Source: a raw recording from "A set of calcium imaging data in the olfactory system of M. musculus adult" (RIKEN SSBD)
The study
In vivo two-photon GCaMP imaging at several levels of the adult mouse olfactory system, comparing activity during nasal airflow (natural breathing, artificial sniffing or continuous flow) and during odors at several dilutions.

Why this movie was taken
It is one trial of many, here with increased nasal airflow (rates unknown); a companion trial uses amyl acetate. The strip lies in olfactory bulb glomeruli; the signal is inferred to come from mitral/tufted cell dendrites. GCaMP (variant and mouse line not recorded) brightens when calcium rises. Artificial sniffing, about 0.6 s per cycle, is inferred. Stimulus times are not recorded; onset near 43 s is inferred from other sampled trials, and the end is unknown. Both panels show the same 497 x 24 µm strip, 0.66 µm per pixel. Top: fluorescence, lightly smoothed. Bottom: dF/F against the 36-41 s mean, 4 µm blur: black no change, red +30%, yellow +80%, white +150% or more, blue -25%, cyan -50%. Frames are 0.106 s apart, each the mean of 3 scans, covering 36.0-63.9 s of a 70 s recording. Motion and bleaching are uncorrected and detector offset is not subtracted.

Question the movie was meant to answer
Does glomerular calcium change when nasal airflow increases, and if so where, when and in what direction?

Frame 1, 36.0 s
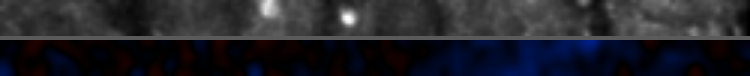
The strip cuts across a row of olfactory bulb glomeruli, where sensory axons expressing the same odorant receptor converge and release glutamate onto mitral and tufted cell dendrites. Periglomerular and short-axon cells shape that transfer through presynaptic and lateral inhibition. GCaMP, inferred to lie in the mitral/tufted dendrites, reports their calcium: the finely textured patches are probably glomerular neuropil, and the darker gaps between them borders or blood vessels. Two compact, much brighter spots may be cell bodies or thick dendrites with high resting calcium or strong expression.

Each inhalation delivers odorant and also presses on the epithelium. In other work many olfactory sensory neurons respond to airflow itself, so faster flow could excite some glomeruli, while recruited inhibition could suppress others. This trial tests that without a deliberate odor.

The increase is not expected until about 43 s, so the tissue is at baseline. Most glomeruli sit near their own mean, with only scattered small deviations that look like noise. One broad stretch of neuropil, about a fifth of the strip, is modestly below its mean. Such coherence suggests a shared dip, probably the trough of a sniff-locked rhythm, although a slight focus shift could also do this; one frame cannot tell.

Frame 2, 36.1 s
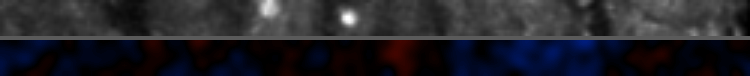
The tissue is still at rest, but the dip now looks more like the state of one glomerulus than random noise. The same stretch of neuropil stays modestly below its mean in a second independent frame, and its edges now fall close to the darker gaps on either side. At roughly 100 µm across, it is about the size of a mouse glomerulus, whose mitral and tufted dendrites share one receptor input and so tend to rise and fall together. The neuropil just beyond one gap has returned to about baseline, which makes a strip-wide focus shift less likely, though not local movement.

A lull between inhalations remains the probable cause. With cycles of about 0.6 s, this 0.1 s step covers only a sixth of one, so the test is whether the glomerulus rebounds within the next few frames. The faint rise in dim neuropil nearby is no larger than the usual flicker, and I would not call it a response.

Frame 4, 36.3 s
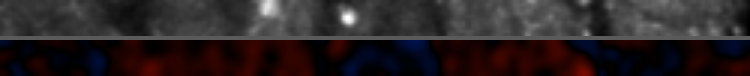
The glomerulus that was in a lull has rebounded, as expected if its mitral and tufted dendrites follow the sniff. Its dendritic calcium climbs from modestly below its mean, through roughly baseline, to modestly above within about 0.2 s, and the rise again stops near the gaps on either side. A fresh volley of glutamate from sensory axons at the next inhalation is the probable cause.

A second stretch of neuropil, beneath and beside the elongated bright structure, also rises in this last step. The dim neuropil between the two dips slightly instead, and the glomerulus beyond the far gap stays near its mean. In other work glomeruli differ in sniff phase and strength, so this patchiness fits, but the middle dip is too weak to call inhibition.

A uniform focus shift would not readily produce this pattern, though paired gain and loss beside one bright punctum suggests slight local movement. One rebound is not yet a rhythm; a repeat near 0.6 s would be.

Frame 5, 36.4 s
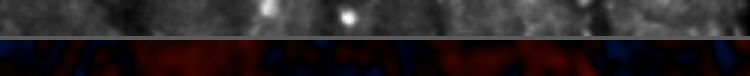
The glomerulus that rebounded holds its modest rise, nearly from gap to gap, rather than climbing further, as expected near the crest of a sniff-driven calcium transient.

The second active stretch splits in two. Its far part, away from that glomerulus, is still rising to about 5% above its mean. The part around the elongated bright structure and toward the rebounding glomerulus has already fallen back to baseline, apart from a small patch beneath the structure. The division lies near a slightly dimmer band, so this stretch may hold two neighbouring glomeruli with different sniff phases rather than one tuft of dendrites; slight movement of such a bright object could also shift its edge, but would not explain the fall in the neuropil beyond it.

The dim neuropil between the two stretches has returned to about its mean, so its brief dip gives no support for lateral inhibition. GCaMP decays more slowly than one frame, so a held signal does not prove continuing glutamate input. A fall over the next few frames would support sniff coupling.

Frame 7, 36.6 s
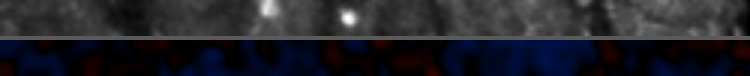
The calcium rise now ends in the glomerulus that had rebounded, which I will call the main glomerulus. Its mitral and tufted dendrites pass through about their mean by 36.5 s and are modestly below it by 36.6 s, again almost from gap to gap. Low, high and low again in roughly 0.6 s matches the inferred sniff cycle, so this is the first full period, though one period still falls short of a proven rhythm. Sensory axon glutamate release probably wanes between inhalations. Because the reference is the mean of a fluctuating signal, falling below it need not mean active inhibition.

The two parts of the second stretch turn down at different times. The part holding the elongated bright structure falls slightly before the main glomerulus and is also below its mean by 36.6 s. The far part falls later, still about 2% up at 36.5 s and just below its mean a frame later. A lag of one frame could be a different sniff phase but needs more cycles. The glomerulus beyond the far gap shows no comparable swing.

The fall is about as quick as the rise, whereas GCaMP usually decays more slowly than it rises, so breathing-linked tissue movement may contribute.

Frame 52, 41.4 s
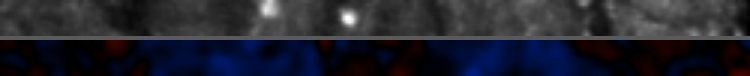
The main glomerulus is still cycling almost five seconds later, so its coupling to the sniff now looks like a sustained rhythm. Its dendritic calcium has swung by about 9-10 percentage points at a steady period of about 0.6 s, with no build-up or adaptation. In the latest cycle it is below the mean at 40.9 s, above it at 41.1-41.2 s and low again by 41.4 s, nearly from gap to gap. Each inhalation probably brings a similar pulse of sensory axon glutamate.

The part of the second stretch around the elongated bright structure keeps the same beat, almost in phase but with roughly half the swing; slower waves of a few percent lasting a second or more partly hide it, so at present even its crests barely reach the mean. The far part swings still less and lags slightly. The outer glomeruli carry a faint version, only 1-2 points. Movement shared by the whole strip would not readily give such unequal swings in similar tissue, though it may add to them.

The dim middle neuropil dips briefly at 41.2 s, near the main glomerulus's crest, but averaged over cycles its dip is too weak to establish lateral inhibition. No flow response is evident before the expected onset.

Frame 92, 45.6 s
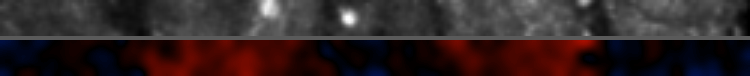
Excitation starts abruptly at 44.0 s, the first clear candidate response to the stronger airflow. In the main glomerulus dendritic calcium goes from a trough about 2% below the mean at 43.9 s to about 6% above it one frame later and 16% by 44.2 s, then peaks near 22% on the next sniff at 44.8 s. By 45.6 s it has already eased to about 8%. The part of the second stretch around the elongated structure rises in the same frame, to about 14%. The far part follows about 0.2 s later and peaks near 12%, strengthening the idea that it is a separate glomerulus.

The sniff-paced swing continues at about its old size, roughly 10 points in the main glomerulus, but now rides on a raised level, so even the troughs stay above the mean. If each inhalation simply drove a proportionally larger pulse, the swing should have grown too. The new component is therefore mostly sustained, probably extra sensory axon release that outlasts the sniff, smoothed by slow GCaMP decay.

A slanting process beneath the elongated structure brightens particularly strongly and is probably a dendrite. The middle neuropil, its bright spot and the outer glomeruli stay within about 1% of their means on average, arguing against a uniform focus shift. In other work artificial sniffing or steady airflow drives sensory axons of only about half of glomeruli (PMC13116878), which fits this selectivity; trace odorants in the air could do the same.

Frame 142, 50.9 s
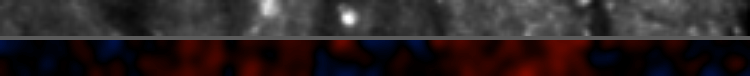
The two responsive stretches are still excited, but most of the sustained rise has faded. In the main glomerulus the level averaged over a sniff falls from about 8% above the mean at 46 s to about 4% by 49-51 s, and by 50.5 s the trough touches the mean. Crests around 50.3 and 50.8 s reach about 8-9% there and 4-7% in the second stretch, against crests of about 4% in the main glomerulus before onset.

The sniff swing itself, about 9-10 points, is no larger or smaller than at rest. The system is therefore losing the added sustained calcium rather than gaining a stronger pulse per sniff. Receptor adaptation could cause this, and adapting glutamate input over repeated sniffs is common with odors (PMC8059884). That work assigns presynaptic inhibition little part in such time courses, so it is a weaker candidate here. Easing airflow is also possible; bleaching alone is unlikely, since the outer glomeruli have lost only about 1%.

The slanting process stays elevated even through the trough and fades more slowly than the main glomerulus, perhaps because calcium clears more slowly in a thick dendrite. The middle neuropil sits about 1.5% low, hardly more than the outer glomeruli, and follows its neighbours' sniff crests no more than weakly, so lateral inhibition is not supported.

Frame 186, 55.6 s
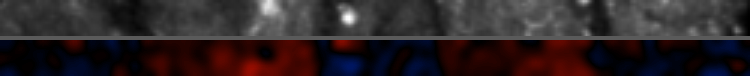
The response has settled to a small residue: over 51-55.6 s the main glomerulus averages only about 2% above its mean, with no further clear decline after about 51.5 s. In the latest full cycle its dendritic calcium crests about 7% above the mean at 54.9-55.0 s, dips about 2% below it by 55.2-55.3 s and has risen again by 55.6 s. The swing remains about 9 points, as at rest, so each inhalation still brings a similar pulse while the level beneath it stays just above its resting value. That plateau suggests airflow drive continues at an adapted level, although a weaker flow would look the same.

Both parts of the second stretch also pulse and stay slightly above their means at the 55.2 s trough, and the slanting process keeps a rise of about 5%. Sensory drive may last longer there, or calcium may clear more slowly.

The middle neuropil sits about 1.4% low, but the outer glomeruli are equally low, so drift or bleaching explains this better than suppression. The bright spot shows a steady paired gain and loss, and the tissue has shifted by nearly 0.5 µm. A shift that small should change the broad neuropil by under 1%, so it does not account for the remaining rise.

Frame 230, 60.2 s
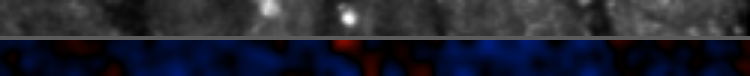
The extra excitation ends abruptly in both responsive stretches. The main glomerulus still crests about 3% above its mean at 56.2 s, drops to about 7% below it by 56.5 s, and from 56.7 s its crests no longer reach the mean. So fast an end after a long plateau points to loss of drive, probably the airflow returning to a lower rate, rather than adaptation. In the companion amyl acetate trial of the same strip, the response ends at almost the same time, near 56.2 s, which supports a stimulus offset.

The main glomerulus now averages about 6% below baseline, yet still swings by about 8 points per sniff, nearly its resting size. Fatigued receptor neurons or lingering inhibition could lower it; so could airflow settling below its starting rate. Both outer glomeruli are 2-3% low, so bleaching or drift explains part. It is unlikely to explain all, because in the odor trial this glomerulus returns to within about 1% of baseline. The slanting process has lost its rise and sits below its mean.

The middle neuropil moves the other way, stepping from slightly low to 1-2% raised after offset, and it now rises at its neighbours' troughs and dips at their crests. Release from lateral inhibition would predict this, but it did not dip when the main glomerulus was most excited, and sniff-linked focus movement of such dim tissue remains possible.

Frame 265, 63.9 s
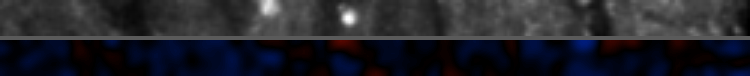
The two responsive stretches have stayed out of their excited state, so the end of the response looks lasting. In the main glomerulus, mitral and tufted dendrites are about 1% below their mean at 63.4 s, about 9% below by 63.7 s and recovering by 63.9 s. The swing of about 8 points per sniff shows that sniff-paced input probably continues, but its crests still fall short of the pre-onset ones. The part around the elongated structure stays slightly low and swings less; the far part is no lower than the outer glomeruli.

The main glomerulus has now stayed 5-6% below baseline for about seven seconds with little recovery. Drift or bleaching may supply the 2% also lost by both outer glomeruli, and the bright spot's paired gain and loss still shows a small shift. The remainder is probably neural: fatigued receptor neurons, lingering inhibition or a resting flow below the starting rate.

The middle neuropil still rises faintly at its neighbours' troughs, which cannot separate released inhibition from focus movement.

Overall, this trial supports selective, reversible excitation of the main glomerulus and the neighbouring stretch, probably two further glomeruli, most likely by stronger airflow, with no convincing suppression elsewhere during the response. One trial cannot exclude trace odorants.

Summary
In glomeruli, sensory axons release glutamate onto mitral and tufted cell dendrites, the inferred source of the GCaMP signal. At rest (36.0-43.9 s), dendritic calcium in the main glomerulus swings by about 9-10 percentage points every 0.60 s, probably because each inhalation brings a pulse of input. The neighbouring stretch is probably two glomeruli: a near part with the elongated bright structure, which keeps the same beat with roughly half the swing, and a far part, which swings less and lags slightly.

At 44.0 s the main glomerulus and the near part jump together within a frame or two; the far part follows about 0.2 s later. The main glomerulus peaks near 22% above its mean at 44.8 s and averages about 14% until 45.6 s. The rise then fades over a few seconds to about 4% by 49-51 s and to a plateau near 2% until 56.2 s. Throughout, the sniff swing hardly changes in size; what rises and falls is the level beneath it. Between 56.2 and 56.5 s the main glomerulus drops, and it stays about 5-6% below baseline to the end, still pulsing.

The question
Largely answered for this trial. Calcium rises in the main glomerulus and the neighbouring stretch, from 44.0 s, strongest in the first two seconds, and falls abruptly at about 56.3 s. The outer glomeruli change by about 1% at onset. They and the middle neuropil show no convincing suppression during the response. Suppression would have been detectable: in the companion amyl acetate trial the same main glomerulus falls by about 8-9% between 43.4 and 56.2 s. That similar window also supports a stimulus-driven response rather than a chance fluctuation. A tissue shift of nearly 0.5 µm develops after onset but persists beyond offset, so it does not explain the response. Airflow is the probable cause, and sniff rate did not change. Without recorded flow, filtered air or repeats, trace odorants and a change in sniff depth remain possible.

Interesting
First, the level rises by about 14% while the sniff swing stays near 10 points. Simply scaling up each inhalation's pulse should enlarge both, so stronger flow may add release that outlasts the inhalation. Movement could also give a constant swing, but the swing is five or more times weaker in the similar tissue of the outer glomeruli. I am fairly confident of the measurement, less of the cause. Imaging sensory axons with a faster sensor while logging nasal pressure would test it.

Second, the sustained rise fades within a few seconds to a small plateau. Receptor adaptation is the simplest explanation; other work gives presynaptic inhibition little role in the time course of glutamate input (PMC8059884). The later undershoot is about 6%, against 2-3% in the outer glomeruli, and this glomerulus is within about 1% of baseline after the odor trial, so bleaching alone is unlikely. Fatigued receptors, lingering inhibition or a lower final flow remain. Longer recordings and graded flow steps would separate them.

Third, resting sniff coupling predicts the flow response: it is strongest in the main glomerulus, then the near part, then the far part, and faintest in the outer glomeruli, which hardly respond. Receptor type may set both, since other work finds airflow responses in sensory axons of only about half of glomeruli, with varying strength (PMC13116878). This is tentative with so few glomeruli; a survey with filtered air, including mice lacking olfactory transduction, would test it.

Fourth, the middle neuropil steps up by about 3% when its neighbours drop at 56.3 s, and then runs opposite to their sniff rhythm. In the odor trial it is likewise faintly raised while the main glomerulus is suppressed. Lateral inhibition could do this, but it did not dip at the strongest excitation near 44.8 s, so focus movement remains possible.

